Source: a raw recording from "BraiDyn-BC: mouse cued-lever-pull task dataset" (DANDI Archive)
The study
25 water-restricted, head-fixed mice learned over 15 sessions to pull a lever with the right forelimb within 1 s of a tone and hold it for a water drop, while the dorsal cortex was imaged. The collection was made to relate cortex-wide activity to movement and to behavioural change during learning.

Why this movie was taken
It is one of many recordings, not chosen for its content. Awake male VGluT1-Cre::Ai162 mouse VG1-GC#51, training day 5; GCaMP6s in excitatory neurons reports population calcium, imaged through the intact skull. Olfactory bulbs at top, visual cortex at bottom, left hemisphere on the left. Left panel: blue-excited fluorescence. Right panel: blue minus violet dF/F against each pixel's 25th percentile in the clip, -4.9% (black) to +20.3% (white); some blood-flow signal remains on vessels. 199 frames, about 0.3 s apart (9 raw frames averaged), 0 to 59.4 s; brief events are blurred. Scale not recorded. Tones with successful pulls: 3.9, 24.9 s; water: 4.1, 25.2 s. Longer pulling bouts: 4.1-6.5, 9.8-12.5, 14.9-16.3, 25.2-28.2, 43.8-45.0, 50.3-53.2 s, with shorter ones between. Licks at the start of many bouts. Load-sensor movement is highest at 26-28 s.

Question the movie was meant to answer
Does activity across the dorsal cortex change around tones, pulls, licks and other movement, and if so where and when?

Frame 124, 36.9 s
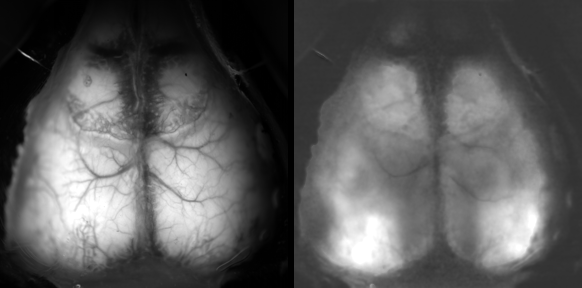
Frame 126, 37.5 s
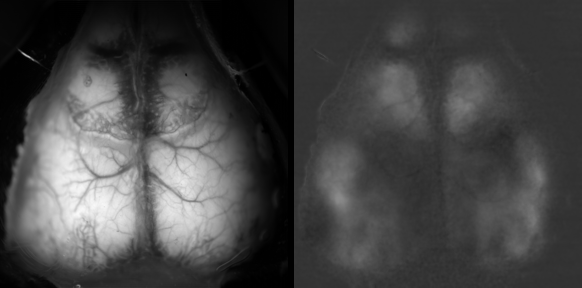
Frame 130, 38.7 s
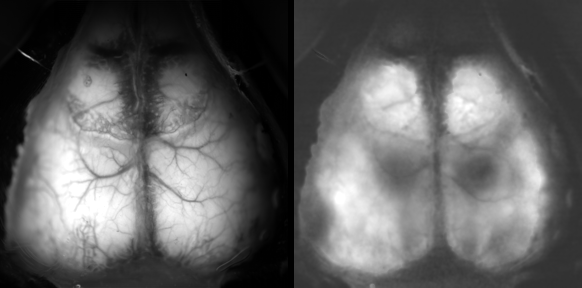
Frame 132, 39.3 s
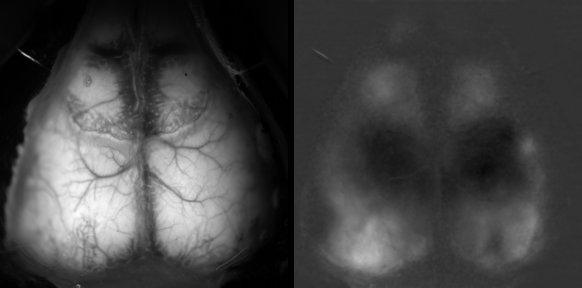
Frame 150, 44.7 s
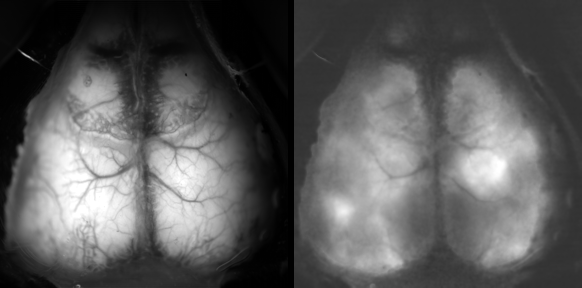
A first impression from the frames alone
Surges recur roughly every 1.5-2.4 s, and the beat continues when no pull is made. Seen: from about 34 s, surges or re-activations fall near 34.2, 35.4, 36.9, 38.7, 40.5, 42.9, 44.7, 46.8, 48.6, 50.4 and 51.9 s, then 54.9, 57.3 and 59.4 s. Most gaps are about 1.5-2.4 s, with deep lows between. Short pulls at 35.3, 36.9, 38.5, 40.6, 42.7 and 46.7 s sit on this sequence. The 48.6 s surge has no recorded pull or lick but falls about midway between the pulls at 46.7 and 50.3 s. Inference: an intrinsic slow alternation, or a rhythmic arousal, whisking or respiratory drive, may set times when a pull is likely, rather than each pull causing a surge. The notes treat these events singly. Peaks were picked by eye, so regularity is not proven. Breathing-rate signal could alias at 0.3 s sampling, although the large amplitude and frame averaging argue against this.

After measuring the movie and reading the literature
Brief two-second beat of frontal-lateral surges mostly tracks pulls
For about 12 seconds in one of six recordings, activity on both sides of a mouse's cortex surged roughly every two seconds, six of seven times beside a lever pull and once without one; the beat then broke, so an internal clock is not shown.

The test that would settle this, paw, face and breathing video over whole sessions, could not be run here.

A mouse that has learned that pulling a lever can bring water keeps pulling when no tone has sounded. In the second half of this clip it made a series of short unrewarded pulls. The reader noticed that frontal and lateral cortex on both sides surged about every two seconds then, including once when no pull was recorded, and asked whether the cortex keeps its own beat.

The surges are real. They reach 10-18% dF/F, match across hemispheres, appear in raw blue fluorescence, and do not come from image motion or averaging. The regularity holds for a shorter stretch than stated. Seven surges from 36.9 to 48.6 s are 1.97 s apart with 0.15 s scatter; a weak one follows near 50.9 s. Then a trough sits where the next was due and later surges are about half a cycle out. Over the whole clip, intervals are no more regular than chance, and the regular run is borderline, p = 0.01 to 0.09 depending on the null and weaker with longer runs. None of five other movies, two from the same mouse, shows it.

Six of the seven surges accompany a pull, and five of those six start no earlier than the pull's 0.3 s frame. That is not general: in 6 of 16 pulls here, and 28 of 78 over six movies, activity was already raised beforehand, partly as decay from an earlier surge. What remains is the surge at 48.6 s, near the predicted 48.70 s, with no recorded pull or lick. It is the only surge near the middle of 29 comparable gaps between pulls. Its map resembles those of short-pull surges (r = 0.79). The source counts only pulls beyond 1 mm, so a small lever, paw, whisker or face movement would go unrecorded; that is inference. Pull timing explains a quarter of the signal, and 44% of the late 0.5 Hz power survives removing it, so something unmeasured contributes.

The source paper does not report this in the parts read. The nearest work, PMC9671502, found 0.2-0.6 Hz oscillations and narrow pull phases in mice making self-initiated pulls, and warned that repeated pulls probably enforce such oscillations. One surge in a pull gap is all that is left as new.

My reading: a short, borderline-regular run of movement-coupled surges (60%). An internal beat gating pulls (20%) rests on one event; a chance run (17%) is not excluded.

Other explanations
1. Intrinsic slow (about 0.5 Hz) alternation or arousal/whisking rhythm that gates pull times: about 20%. For: one well-timed surge without a pull; residual 0.5 Hz power after the pull fit; activity already raised before 6 of 16 pulls here (28 of 78 overall); a related precedent (PMC9671502). Against: the beat breaks after about eight cycles; 0 of 5 other movies show it; 1 of 29 long pull gaps has a mid-gap surge; within the regular run 5 of 6 pull surges start no earlier than the pull's frame. Phase locking of short unlicked pulls (R = 0.97) is circular, because surges peak at the pulls. A premotor lead under 0.3 s cannot be excluded.

2. Chance run of irregular surges picked afterwards: about 17%. For: p is 0.05-0.09 against nulls that keep the clip's spectrum, larger with eight or ten gaps, and not corrected for six movies. Against: p = 0.01 against AR(1), and p = 0.005 for late power against an AR(2) fitted to the first half (half not chosen blind).

3. Aberrant interictal-like events of GCaMP mice: about 2%. For: this clip has 8 narrow (0.54-0.74 s) surges over 9%, against 0-2 in other movies; published events recur at 0.1-0.5 Hz (PMC5604087). Against: variable maps, mostly pull-locked, and the source paper reports no such activity.

4. Projection, averaging or excerpting: about 1%. Averaging nine frames passes 0.19 of a 2.8 Hz breathing signal, which would alias near 0.5 Hz, and 0.96 of a true 0.5 Hz one, so a 10% surge would need over 50% raw modulation. The 25th-percentile baseline and fixed linear contrast are static per pixel and cannot make a beat. Motion, background and violet subtraction are excluded. Excerpting matters differently: one chosen minute of 30 cannot show how often such runs occur. The 0.3 s sampling limits interval precision and hides short leads.

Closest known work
Nearest: PMC9671502 (opened, passages). Same: mice pulling a lever at self-chosen times under wide-field calcium imaging. Pre-pull activity is slow oscillation, 0.2-0.6 Hz in session averages, strongest in limb and motor cortex; pulls fall at narrow phases. They say the oscillations are 'likely enforced by repetitive and stereotyped recent lever pulls'. Differs: rewarded self-initiated pulls, averaged over sessions. Left as new here: one surge on the beat in a gap between pulls, n = 1.

PMC13738511 (bioRxiv) and PMC13746218 (arXiv), opened, abstract only. Same: phase of spontaneous cortex-wide dynamics in mice predicts whether a cue elicits a lever pull. Differs: rotational modes from rest, cued pulls; whether this dataset was used could not be checked.

PMC13326863 (opened, passages). Same: brief spontaneous whisk/body twitches without locomotion, followed by pupil dilation and represented in cortex; a candidate for the surge without a pull. Differs: auditory cortex, no 2 s beat in the passages read.

PMC5604087 (opened, passages). Same: brief, large wide-field events at 0.1-0.5 Hz. Differs: epileptiform, stereotyped, mostly Emx1-Cre;Ai93; none in Slc17a7-Cre;Ai95.

PMC7758730 (not opened; search result only): low-frequency cortical state fluctuations follow task engagement.

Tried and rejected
Global rhythm across the clip: rejected, interval CV 0.44, no more regular than surrogates. Beat as a general property of the mouse or task: not found in 5 movies; mid-gap surge in 1 of 29 gaps. Motion, violet subtraction and background as sources: rejected. Breathing alias: rejected on amplitude. Pull-phase locking as proof of gating: rejected as circular. Fixed clock to the end of the clip: rejected. My own statement that no slow lead precedes pulls: withdrawn as a general claim after; it holds only for 5 of 6 pulls in the regular run. Pull-evoked FIR as full explanation: rejected, R2 0.25 and 44% of late 0.5 Hz power left; it uses onsets only. Not run: full-session 30 Hz spectrum, videos, respiration. The one-minute clip holds about 25 surges, so a weak rhythm elsewhere could be missed.

